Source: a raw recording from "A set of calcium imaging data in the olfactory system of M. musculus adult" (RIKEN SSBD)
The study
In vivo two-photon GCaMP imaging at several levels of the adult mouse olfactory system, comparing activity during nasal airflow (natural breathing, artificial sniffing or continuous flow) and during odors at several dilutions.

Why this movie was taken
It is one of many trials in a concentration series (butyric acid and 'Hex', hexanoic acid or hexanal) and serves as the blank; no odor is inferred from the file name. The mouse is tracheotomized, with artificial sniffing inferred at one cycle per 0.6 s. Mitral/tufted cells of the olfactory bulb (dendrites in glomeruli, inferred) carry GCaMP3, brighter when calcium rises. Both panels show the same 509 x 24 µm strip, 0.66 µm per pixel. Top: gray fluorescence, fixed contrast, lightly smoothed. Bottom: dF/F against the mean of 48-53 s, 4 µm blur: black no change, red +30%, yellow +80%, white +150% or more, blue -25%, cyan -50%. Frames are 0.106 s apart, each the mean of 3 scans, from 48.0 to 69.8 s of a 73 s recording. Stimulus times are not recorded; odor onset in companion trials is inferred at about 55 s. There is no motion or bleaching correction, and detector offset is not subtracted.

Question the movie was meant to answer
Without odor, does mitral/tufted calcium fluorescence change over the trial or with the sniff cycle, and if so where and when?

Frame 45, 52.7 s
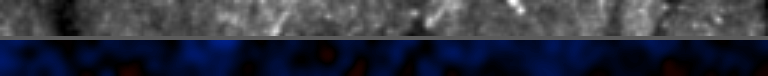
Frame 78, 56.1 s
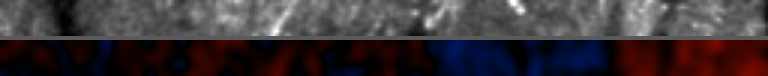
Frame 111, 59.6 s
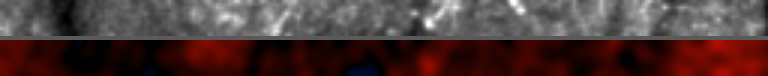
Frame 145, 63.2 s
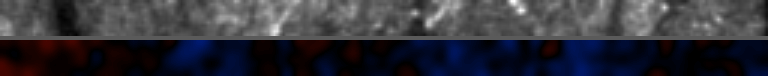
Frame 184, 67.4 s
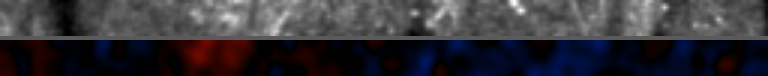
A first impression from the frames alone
The bright band responds with the terminal neuropil at first, drops out early, then falls below baseline. At 56.0 s the band is as active as the terminal neuropil. At 58.6, 59.1 and 59.6 s it is near its mean or only weakly raised while the terminal neuropil still pulses strongly, and at 62.3 s the band alone is clearly below its mean with its outline preserved. The notes treat band and terminal end as switching on together but do not follow this split. Inference: two neighboring compartments have phasic and sustained responses to the same stimulus, through faster adaptation of another receptor type, stronger feedback inhibition, or different mitral and tufted contributions. The later dip could be an after-inhibition.

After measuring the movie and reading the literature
Bright band keeps pulsing; early drop-out not real
In this single no-odor trial the bright strip seemed to stop responding early because the stills happened to fall in the low half of its sniff-linked pulsing; it in fact pulses above its resting range in all 11 cycles, only more weakly than its neighbor, and then shows one brief shallow dip of uncertain meaning.

The bright band and the terminal neuropil are two compartments of mitral/tufted dendrite, probably different glomeruli. The first reader saw them light up together in a no-odor trial, then saw the band go quiet while its neighbor pulsed on, and finally saw it fall below baseline.

The decisive repeat, a second blank or weaker butyric acid, was not available, so everything about the blank rests on one trial in one mouse. None of the four other movies shows the proposed split.

The stills are described correctly, but the drop-out is not real. Fluorescence rises and falls with each artificial sniff, about every 0.6 s, and all 12 stills tested between 55.4 and 61.0 s fall in the low half of that cycle. In the full sequence the band rises above its highest resting peak in 11 of 11 stimulus cycles, as does its neighbor, and both stop near 61.3-61.5 s. The band has a lower mean response and swings more at rest (0.119 against 0.076), so its troughs touch baseline. Choosing stills is enough to produce the impression; averaging, blur and detector offset are not enough to create or remove the difference.

Some measurements speak the other way. The band's peaks decline from 0.228 to 0.171 while the neighbor's barely change. The ratio of cycle means falls from 0.77 to 0.56; tests give p=0.044 to 0.077. Hex900 shows a similar decline (p=0.007), Hex8100 does not. Mild faster adaptation is possible.

The later dip is mixed. Its depth is ordinary: 2 of 23 resting cycles go as low, one before any stimulus. Yet its cycle mean is below 23 of 23 resting cycles, and at matched sniff phase it is below 21 of 21 resting frames. It lasts under one cycle and was selected after looking. Neither 'Hex' trial dips after offset. After-inhibition is neither shown nor excluded.

What is seen across trials is different tuning: the band responds about 3 to 7 times more than its neighbor in 2 of 2 'Hex' trials, while both surge above +110% in 2 of 2 butyric acid trials and later fall below baseline. After butyric acid the band regains its sniff rhythm 1.2 to 3.0 s earlier, in 2 of 2 trials. Receptor identity, inhibition and cell type are untested.

The nearest paper opened, PMC8059884, already describes adapting, sustained and suppressed glomeruli side by side. Why a blank evokes a response is separate; trace butyric acid is my inference. The probable source paper could not be opened. Verdict: correct frames, misleading sampling, no established new finding.

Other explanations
1) Faster adaptation of the band. As a drop-out: under 5% (against: 11 of 11 raised cycles). As a mild relative decline: about 30%. For: peaks fall 0.228 to 0.171 while the terminal's barely change; ratio 0.77 to 0.56; difference regression p=0.044; Hex900 p=0.007. Against: permutation p=0.077 in the blank, p=0.28 in Hex8100, band slope p=0.55, few and possibly autocorrelated cycles.
2) After-inhibition of the band in the blank: about 25%. For: just after offset, lowest cycle mean, lower than 21 of 21 phase-matched resting frames, and in 2 of 2 butyric acid trials the band goes to -0.17 to -0.19, though starting during the odor. Against: one cycle of one trial, chosen after looking; as deep a trough at 53.2 s with no stimulus; no post-offset dip in 2 of 2 'Hex' trials (+9.2 and +6.1% at 61.5-63 s).
3) Mitral versus tufted contribution: untestable here, no cell labels and one plane. About 10%.
4) Motion, focus or bleaching: under 5% for the split; lateral shift is negligible. Axial motion cannot be measured, and slow drift may add a few percent to late negatives.

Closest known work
Nearest opened: PMC8059884 (passages). Glutamate and calcium imaging at MT dendrites: glomeruli in one field show sustained, adapting, facilitating or suppressive responses over successive inhalations, with more adaptation at higher concentration. Same: neighboring units with different dynamics. Differs: real odors, no blank. Left as new: nothing established; at most a weak relative decline in one blank.
PMC11908152 (passages opened): MT glomeruli with suppression and non-monotonic concentration responses, commoner in sensitive glomeruli. Differs: nothing on a split in a blank in the passages read.
PMC7378796 (passages opened): sniff-locking of OSN, mitral and tufted signals; supports the ordinary reading of the pulses.
PMC4672005 (abstract only): MTC responses change with concentration and adaptation.
PMC3610170 (abstract only): MTC activity predicted from sniff timing.

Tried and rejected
Rejected: early drop-out (11 of 11 cycles raised); lateral motion, saturation and repeated frames as causes; a large phase lag (13 ms).

Not rejected, and against my reading: the weak relative decline (p=0.044 to 0.077) with late peaks lower by a quarter in the band only; Hex900 decline p=0.007; the 62.3 s dip, which is lowest by cycle mean and lower than 21 of 21 phase-matched frames. My first report called this dip simply ordinary; it is ordinary in absolute depth only, and 62.3 s is at 273 degrees, not a trough of the terminal rhythm.

Could processing have produced it? Excerpting into stills: yes for the drop-out. Three-scan averaging leaves about 5.6 frames per cycle and blunts peaks in both regions alike, so it could not create the split. The 4 µm blur is small against the 18 µm band ROI and 19 µm separation between ROIs. Unsubtracted offset changes the ratio's size, not its downward direction.

